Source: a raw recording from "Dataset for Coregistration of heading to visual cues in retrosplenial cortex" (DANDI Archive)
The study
The authors image calcium activity in mouse retrosplenial cortex, in local neurons or incoming axons, to ask how this region relates the sense of heading to visual landmarks. An awake, head-fixed mouse stands in an air-floated circular chamber with cues on its wall; a motor turns the chamber and the mouse walks with the floor, so its heading relative to the cues changes while its head stays still.

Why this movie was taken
It is one of many recordings, from a session in which wall cues were swapped between recordings. Male mouse SKKS088; excitatory neurons (Slc17a7-Cre) express GCaMP6s, brighter when a neuron fires. One grey panel shows two-photon fluorescence of cell bodies and neuropil; 2.18 µm per pixel, field about 830 µm wide. The chamber is still from 0 to 3.8 s (heading about 100 degrees), then turns at about 21 degrees/s to 53.7 s, returning to the starting heading at 21.5 and 39.1 s. The clip is an excerpt of 180 frames, 0.3 s apart, each averaging three raw frames, binned 2x2 and lightly smoothed, at fixed contrast, with no motion or bleaching correction. Which cue set was used and whether lights were on are not recorded; the picture may be rotated or mirrored.

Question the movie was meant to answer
Does fluorescence of individual cells or of the neuropil vary with chamber movement or heading, and if so, does any pattern repeat across turns?

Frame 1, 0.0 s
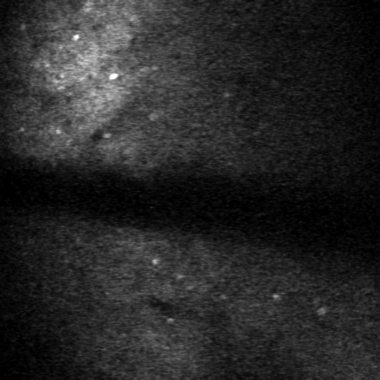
Excitatory neurons of the mouse retrosplenial cortex fill this field, and their GCaMP6s brightens when firing lets calcium into the cell. In other work, this region receives heading signals from the anterior thalamus and landmark information from visual cortex, so a neuron here can be tuned to heading, to what the mouse sees, or to both. Rotating the chamber changes heading relative to the cues while the head stays fixed, which largely removes the vestibular turning signal; walking and visual flow remain. GCaMP6s decays over about a second or more, so at 21 degrees/s a brief burst would smear across tens of degrees.

The chamber is now still, at about 100 degrees. Only a scattering of cell bodies stands out, two of them very bright, above a diffuse glow from neuropil, the mesh of dendrites and axons. One frame cannot separate recent firing from high resting indicator, and silent neurons may be hidden in the glow. The neuropil's patchiness probably reflects uneven expression, depth or illumination rather than activity. The broad dark band is probably a large surface vein, perhaps the midline sinus, whose blood absorbs light and shadows the cortex below; smaller dark gaps are probably lesser vessels. This resting state is the baseline for the turns.

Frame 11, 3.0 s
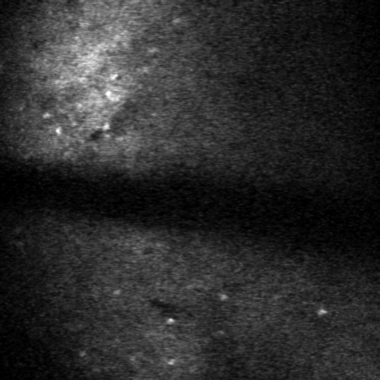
Retrosplenial neurons are already changing their activity before the chamber moves, and different cells do so at different times. The two brightest cells, both far from the large vein, lose calcium separately: one dims from about 1.2 s and is faint by 2.7 s, while its neighbour stays bright through 2.4 s and is much dimmer after 3.0 s. This answers an earlier doubt, since most of their brightness reflected recent firing, not high resting indicator. Each falls with a time constant near 2 s, which fits GCaMP6s decay after spiking slows or stops.

Meanwhile, a cell nearer the vein brightens by 2.1 s, and several neighbours light up together at 2.7 to 3.0 s. Across the vein, some cells fade while others brighten. The whole field dims by about 6% at 1.5 s without moving sideways, so single readings there are doubtful, but opposite changes among cells that hold position argue against focus drift as the main cause.

The neuropil fluctuates by about 10% or less, rising slightly toward 3.0 s. With heading fixed, turning cannot explain these transients; spontaneous activity, eye movements, attempted walking or arousal could. A single transient during turning will therefore be weak evidence of heading tuning.

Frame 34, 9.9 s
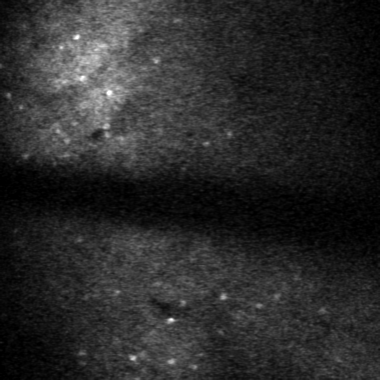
Retrosplenial cortex holds a larger active set while the chamber turns, but much of it was recruited in the last second of rest, so motion onset did not trigger it. Of 70 cells that light up at some point, about seven are active up to 2.4 s, ten to fourteen at 3.0 to 3.6 s, and about twelve on average once turning. Most cells active in this first third of a turn were already lit before motion. Near the vein, several of them peak by about 5 s, some 25 degrees into the turn, and one fades by 6.6 s. From 6.0 s one of the two cells that were brightest at rest returns, far from the vein. A neighbour of it brightens by 7.5 s, and both are lit at 9.9 s, after about 120 degrees. The returned cell's persistence outlasts a single GCaMP6s decay, so it probably keeps firing or fires repeatedly. Across the vein, one cell peaks around 5.4 to 6.3 s, and others join later.

Staggered onsets could reflect heading or passing cues, while the recruitment before motion points to arousal, movement or spontaneous activity. The neuropil shows no clear turn-locked change. Heading-tuned cells should repeat about 17.5 s later, so a peak at 5.4 s would recur near 22.9 s.

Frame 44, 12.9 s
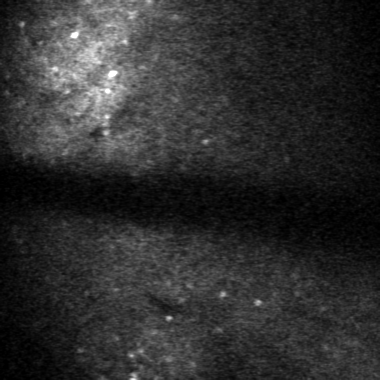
Retrosplenial activity narrows and then surges as the chamber nears half a turn. Of three bright cells far from the large vein, the middle one drops by 10.5 s. The other two remain bright through roughly 60 degrees of turning, suggesting sustained or repeated firing rather than narrow heading tuning. Several weaker cells near the vein fade by 12.0 s, and one across it fades too while its neighbours stay lit.

The strongest response comes late, and it is a return: the second of the two cells that dominated at rest, dark since about 5 s, is inconspicuous at 12.3 s but very bright at 12.9 s. Its steep rise fits a spike burst, and it has now fired at headings about half a turn apart, which already argues against one narrow heading. Other cells brighten with it, and the neuropil rises by about 20% on its side of the vein and 9% across it. The tissue shifts by about 4 µm between 12.0 and 12.9 s, so a focus change may contribute, but arousal or movement could have recruited them together. Heading tuning predicts a repeat near 30.4 s.

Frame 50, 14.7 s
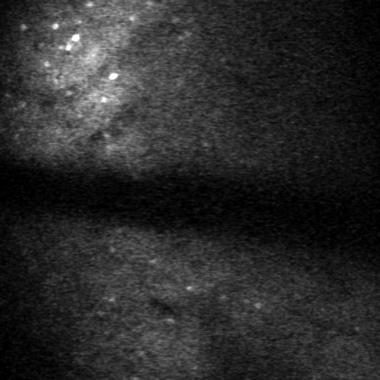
Just past half a turn, retrosplenial cortex passes through a shared surge and then recruits further neurons, over about 37 degrees of rotation. The far pair that was brightest at rest stays lit, so both probably keep firing. At least six other cells on that side come on almost together by 13.2 s, a closely spaced pair follows by 14.1 s, and another cell by 14.4 s. Next to the vein, two cells are visible together until 14.4 s, then fade. Across it, most previously bright cells weaken, but another appears by 14.4 s.

The neuropil brightens on both sides of the vein, peaking at 13.2 to 13.8 s, up to about 20% above its 12.0 s level on the brighter side and 10% across. It is still raised at 14.4 s. The tissue swings back about 7 µm between 13.2 and 14.1 s. The neuropil signal and the new cells outlast the swing, as GCaMP6s would after a burst. The fine background pattern is also still altered at 14.7 s, so a small depth change probably hides some cells and reveals others; some cells dim faster than GCaMP6s decays. The 14.4 s onset, after the tissue settles, is the safest evidence of firing. If it reflects heading, it should recur near 31.9 s.

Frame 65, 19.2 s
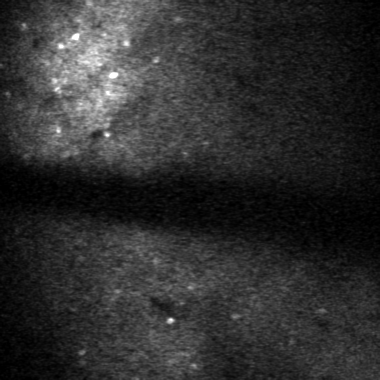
As the chamber nears the end of its first turn, retrosplenial activity passes to other neurons, then the two long-active ones return. A cell near the vein lights up by 16.2 s; it is the one that was active around motion onset, so it fires at more than one heading. A cell across the vein, faint at 14.7 s, brightens with it and is still bright at 19.2 s, about 60 degrees later, so both probably keep firing. A close pair follows by 17.7 s, and another cell peaks near 18.6 s.

The two far cells dim from 16.8 s, at a rate fitting GCaMP6s decay, then brighten steeply at 18.9 to 19.2 s. They therefore fire in bouts rather than continuously, and so far neither fits tuning to one narrow heading. Other cells brighten with them, and the neuropil rises by about 15 to 18% on both sides of the vein, as large a rise as at 13.2 s. The tissue jumps about 3 µm at 18.9 s and is back within 0.3 s, while the brightening lasts, so a displaced image alone does not explain it. Shared drive such as arousal or movement fits better. Heading tuning predicts repeats of the 16.2 and 19.2 s onsets near 33.8 and 36.7 s.

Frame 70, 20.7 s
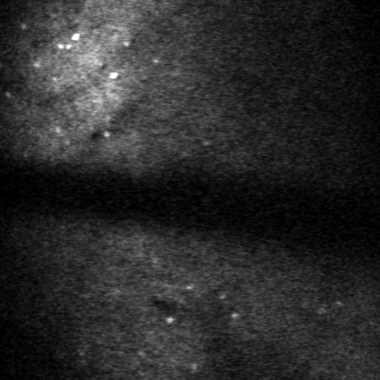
Retrosplenial activity passes to a few more neurons as the chamber comes within about 20 degrees of its starting heading, while the strongest cells hold on. The two brightest stay lit through 20.7 s, about 30 degrees past the 19.2 s surge, so they probably keep firing. A cell close to one of them switches on at 19.5 to 19.8 s and stays bright; that local, lasting rise fits a spike burst better than a general focus change. The same cell also fired at 14.1 s, about 115 degrees earlier, so it is not tuned to one narrow heading. Another outlying cell appears by 20.1 s, and across the vein two neighbours brighten by 20.7 s, though this last rise is too recent to trust.

Meanwhile a small cluster and one cell near the vein fade, as does a cell across it, and the neuropil falls back by about 9 to 14% on both sides of the vein, so much of the 19.2 s recruitment was a shared transient. A few cells dip and recover within about 0.6 s, probably a brief focus change, which may contribute to these losses.

Heading tuning predicts repeats near 37.2 to 37.5 s and 37.8 s.

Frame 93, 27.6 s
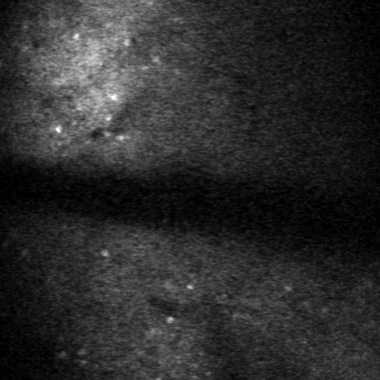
As the second turn begins, retrosplenial cortex does not simply replay its first-turn sequence. The two far cells weaken by 22.8 s, rebound at 23.4 to 24.3 s and then fade; by 27.6 s one keeps about two thirds of its brightness and the other is nearly dark. At this heading one turn earlier, at 9.9 s, the first was also lit and the second dark, so this comparison does not count against heading.

The neuropil takes part in the rebound, rising by 12 to 14% on both sides of the vein around 23.7 s and settling by about 25 s, while the tissue moves about 2 µm. Shared drive and a small focus change could both contribute. The first turn showed no such rise at this heading.

A cell near the vein brightens sharply by 22.5 s, close to one turn after the 5.4 s activity. It is the cell that lit before motion at 2.1 s and again at 16.2 s, and it stays on through 27.6 s, or roughly 100 degrees, so any heading tuning is broad. Two more cells on its side of the vein fire by 26.4 s. Across the vein another appears at 27.0 s, where one faded cell also returns.

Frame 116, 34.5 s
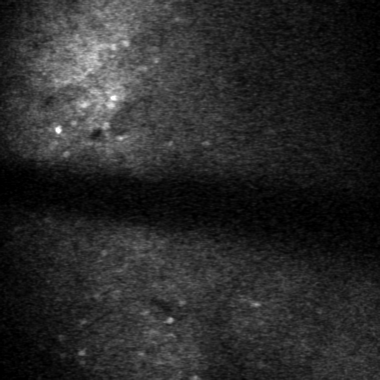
Retrosplenial neurons near the vein now carry most of the activity through 140 degrees or so of turning, while the strongest first-turn cells far from it stay quiet. One cell near the vein stays bright throughout and strengthens by 33.3 s. It is the cell that lit at 22.5 s, so it must keep firing over more than half a turn, which weakens narrow heading tuning. A neighbour farther from the vein brightens at about 29.7 s and weakens by 34.5 s; two others peak near 31.2 s. Across the vein, one cell lights up by 28.2 s and stays on while several fade.

Nothing matches the 12.9 s surge at its predicted repeat: at 30.6 s both far cells are nearly dark, and the group that came on by 13.2 s stays silent. The neuropil does rise by about 8 to 11% on both sides of the vein at 31.2 to 31.5 s, with only about 1.5 µm of tissue movement. By 33.6 s a few dim cells appear on the brighter side. The 16.2 s onsets do not recur at their predicted 33.8 s, since both of those cells, one near the vein and one across it, were already lit. This counts against a heading-triggered start, though not against broad tuning.

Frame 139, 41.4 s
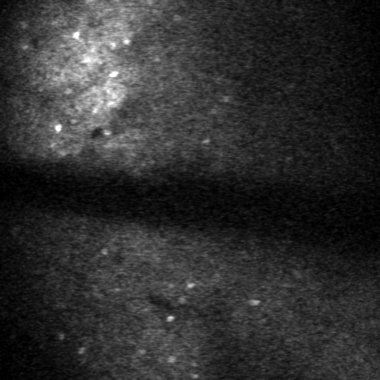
Retrosplenial cortex quiets as the second turn ends, then abruptly recruits many neurons early in the third. After a brief, weak rise at 35.4 to 35.7 s, several cells dim together by 36.9 s, when heading tuning predicted a repeat of the 19.2 s surge; this weakens heading as its cause. The long-active cell near the vein also weakens, then brightens again by 41.4 s, so it probably fires in bouts. A cell farther from the vein is lit, with dips, from 37.5 to 40.8 s.

By 41.4 s the far pair, quiet for most of this turn, lights up together, others brighten on both sides, and the neuropil rises by 17 to 21% on both sides of the vein, much as it did near 13.2 and 19.5 s. This comes close to one turn after the 24.0 s rebound, but the first turn showed no matching surge. The tissue also shifts by about 3.5 µm between 40.2 and 41.4 s. The mouse may have moved, combining arousal-driven firing with a focus change; because the cell lit earlier fades as its neighbours brighten, uniform refocusing is an incomplete explanation.

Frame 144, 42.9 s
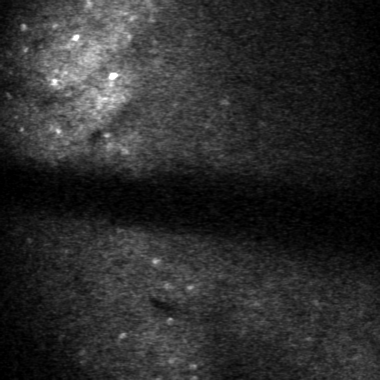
Retrosplenial cortex follows the 41.4 s recruitment with a handover between neurons, over about 30 degrees of turning, on top of a receding neuropil signal. Far from the vein, both cells of the long-active pair stay bright, so they probably keep firing, while another cell on that side dims steadily at a pace fitting GCaMP6s decay. Another switches on by 42.0 s and remains lit. Two cells close to the vein rise at 42.3 to 42.6 s, then weaken. Across the vein, one new cell appears at 42.3 s and another at 42.6 s, while an earlier bright one has largely faded. The neuropil peaks at 41.7 s and falls by about 10% by 42.9 s.

Several of the cells that came on together by 13.2 s light up again here, more weakly, although the heading differs by about 135 degrees. Both episodes followed a tissue shift of several micrometres; here it swings back about 4.5 µm, so movement, arousal or a change of focal plane fits this group better than heading. One of the far pair has risen near this heading in all three turns, at 6.0, 24.0 and 41.4 s, so a heading contribution remains possible for it, but it was bright at many other headings too.

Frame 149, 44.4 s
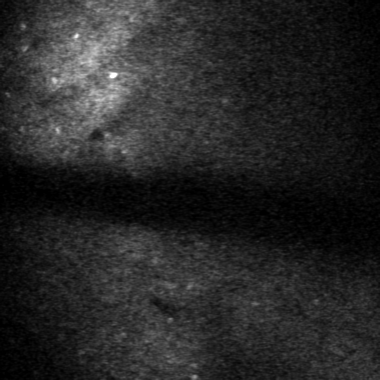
Retrosplenial cortex quiets again over about 30 degrees of turning, leaving one strongly active neuron. That cell, one of the far pair, stays very bright through 44.4 s, so it probably keeps firing. Its partner weakens from 43.5 s without going dark, and another on that side dims by 43.8 s, then partly recovers. Across the vein, one cell fades between 43.2 and 43.8 s, and another drops over the same period.

The neuropil takes part in the quieting: it falls by about 11% on both sides of the vein during this interval, back to its level before the 41.4 s surge. Less spiking followed by GCaMP6s decay could explain these losses. The tissue now drifts only about 1 µm, but a small vessel shadow has been about a third broader since 42 s than at 40 s. That could be a lingering change in focal depth, which would also hide cells, or some dilation.

This rise near 41.4 s and fade by 44.4 s roughly repeats the 24.0 to 26.4 s episode one turn later. Heading or cues could drive both, but the tissue moved both times, so movement locked to the turn could mimic tuning; in the first turn one of the far pair instead stayed lit at this heading while the other was dark.

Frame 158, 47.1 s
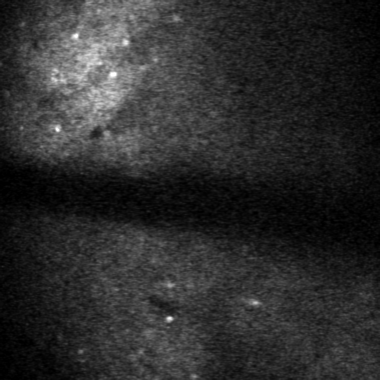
Retrosplenial activity spreads to the vein's neighbours and across it over about 57 degrees of turning. One cell near the vein brightens sharply by 44.7 to 45.0 s and remains lit through 47.1 s, so it probably keeps firing. Across the vein, one cell rises from about 45.6 s and another from 46.2 s, both strong by 46.8 s; such gradual, local rises fit spiking better than general refocusing. The first of these also returned near 27.6 s, at a similar heading one turn earlier. It remains a candidate for a heading or cue response, but a weak one, because it has been lit at many other headings and before motion.

The dominant far cell weakens from 45.6 s and is much reduced at 46.8 s, as is its partner, yet both return at 47.1 s with a third cell. The slow fall fits GCaMP6s decay and the joint return a shared spike burst, but a brief focus change could also hide and restore them. The near-vein cell's persistence argues against a uniform focus loss. The neuropil starts to rise with the return, by about 7 to 10% on both sides of the vein at 47.1 s, as the tissue begins to move by about 1 µm.

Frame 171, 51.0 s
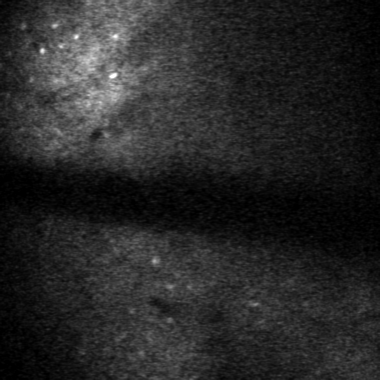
Retrosplenial cortex recruits many neurons at once, then narrows to a smaller active set over about 80 degrees of turning. At 47.4 to 47.7 s the far pair is bright, numerous others light up around it, and the neuropil reaches its highest level so far, up by 13 to 26% on both sides of the vein, fitting a shared spike burst with synaptic input. Most cells nearer the vein fade by 49.2 s. The tissue swings about 8 µm between 47.7 and 48.6 s and the background pattern changes, so a depth change probably contributes to losses and gains.

The dominant cell and a far cluster outlast the swing, so they probably keep firing. Within the cluster, one cell fades by 51.0 s as another brightens. Across the vein, one cell declines while another rises by 49.2 s, then weakens: local handovers that refocusing explains poorly.

The burst falls within about 10 degrees of the 13.2 s surge two turns earlier, and the same six cells that came on then come on again. In the second turn, at this heading, those cells stayed silent and the tissue barely moved, while several of them fired at a different heading at 41.7 s, when it did move. The group therefore follows movement of the tissue, and probably of the animal, more closely than heading.

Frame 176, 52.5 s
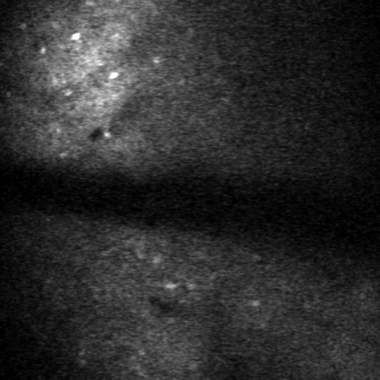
Retrosplenial activity passes to another set of neurons over about 30 degrees of turning, while the dominant far cell stays lit apart from a slight dip at 51.6 to 51.9 s. Its long-standing partner, weakened at 51.6 s, rises steeply to become very bright by 52.2 s as two of its neighbours fade, a local handover that fits a spike burst better than refocusing. A cell beside a small vessel builds from 51.9 to 52.5 s, and an outlying one stays on from 51.6 s. Across the vein, one cell fades while another strengthens by 51.9 s.

A cell nearer the vein than the dominant one appears at 51.6 s but is weak again by 52.2 s, too fast for GCaMP6s decay alone, so focus probably contributes. The neuropil brightens by about 12 to 17% on both sides of the vein between 51.3 and 52.5 s, with about 2 µm of tissue movement, so shared drive probably adds to the local handovers.

Heading tuning predicted a repeat of the 16.2 s onsets near 51.2 s. The two cells concerned, one near the vein and one across it, both stay dark, which counts against heading for them.

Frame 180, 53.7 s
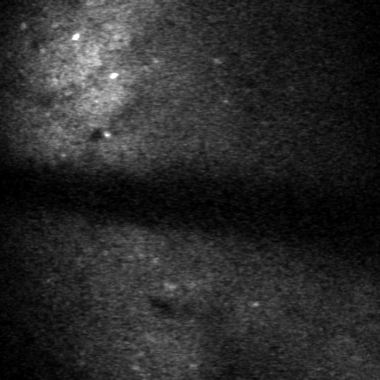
Retrosplenial activity narrows again over the last 25 degrees or so of turning. Both cells of the far pair stay very bright, so they probably keep firing. An outlying cell and one between the cluster and the vein fade progressively by 53.4 to 53.7 s, fitting GCaMP6s decay. Across the vein, one bright cell weakens while another remains visible. The cell beside the small vessel dips at 53.4 s and recovers, as does one across the vein at 53.1 s; slight movement or focus change could explain both. A weak cell far from the active cluster appears intermittently from 52.8 s.

The neuropil slips back by about 7 to 10% on both sides of the vein by 53.4 s. Over nearly three turns, individual neurons vary strongly, including before motion, but no whole-population sequence repeats: the active set at one heading is no more like itself a turn later than like the set at other headings. Shared surges instead tend to follow tissue movement, the largest after 12.3 and 47.1 s. A few candidate responses recur near one heading, yet three turns and possible depth changes leave heading tuning unproven. The next predicted repeat of the 19.2 s surge falls just after the clip.

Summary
Retrosplenial excitatory neurons fire in bouts, and GCaMP6s turns each bout into a calcium signal lasting about two seconds or more. Known inputs carry heading, vision and arousal. About seven of 70 cells that could be followed were active early in the rest period, and recruitment to fourteen came just before the chamber moved at 3.9 s. The first turn brought shared surges near 13.2 and 19.2 s. The second did not replay them: far cells rebounded at 24.0 s and then faded, and a cell near the vein dominated through 34.5 s. The third brought surges at 41.4 and 47.7 s and a smaller active set by 53.7 s.

Cells can be followed by position. Two far cells, about 120 µm apart, are the pair that is bright at 0.0, 14.7 and 53.7 s, and several later "new" responses are their returns.

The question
The movie answers partly. Individual cells clearly vary, and they do so before motion too, so chamber movement is not required. The neuropil also varies, by about 10 to 25%, on both sides of the vein at once, near 13.2, 19.5, 23.7, 31.5, 41.7, 47.7 and 52.5 s. Chamber rotation was steady throughout, so speed cannot explain these rises; most accompany small tissue movements. No whole-population pattern repeats: active sets at matched headings are no more alike than at mismatched ones, and about as many single cells repeat as chance would give. At one heading, the far pair was fading at 16.8 s, quiet at 34.5 s and bright at 52.2 s, which argues against heading as its main drive. The rises at 24.0 and 41.4 s are a partial repeat, and neuropil rises recur near half a turn (13.2, 31.5, 47.7 s), but the first series lacks a first-turn match and the second differs in size and cells. Under three turns, with possible depth changes, cannot settle heading tuning.

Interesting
1. The far pair is often active together, at rest and while turning (correlation about 0.6, higher than 97% of cell pairs), yet one can fire for seconds while the other is dark, as at 6 to 12 s. They may share input or an internal-state drive. The co-activity is fairly sure, its cause unknown. Recordings with pupil and running measured would test this.

2. The same six cells came on together near 13.2 and 47.7 s, both about half a turn, but were silent at that heading in the second turn, when the tissue barely moved. Several fired weakly at 41.7 s, at another heading, after another tissue shift. The group probably follows the animal's movement or arousal. A changed focal plane is the main alternative, since the background pattern also changed for two or three seconds each time. Volume imaging or a calcium-insensitive second label would separate these.

3. Neuropil rises peak within about 0.3 s of tissue shifts and outlast them by a second or more. In three other recordings from these experiments, one showing similar cortex in this mouse, shifts of 3 to 4 µm often came without such a rise, so displacement alone does not brighten the neuropil. Arousal or effort may link firing and brain movement. A small vessel shadow is about a third broader at 42 to 45 s than at 40 s; dilation is possible, but a depth change is as likely. A vessel dye and behaviour tracking would test both.

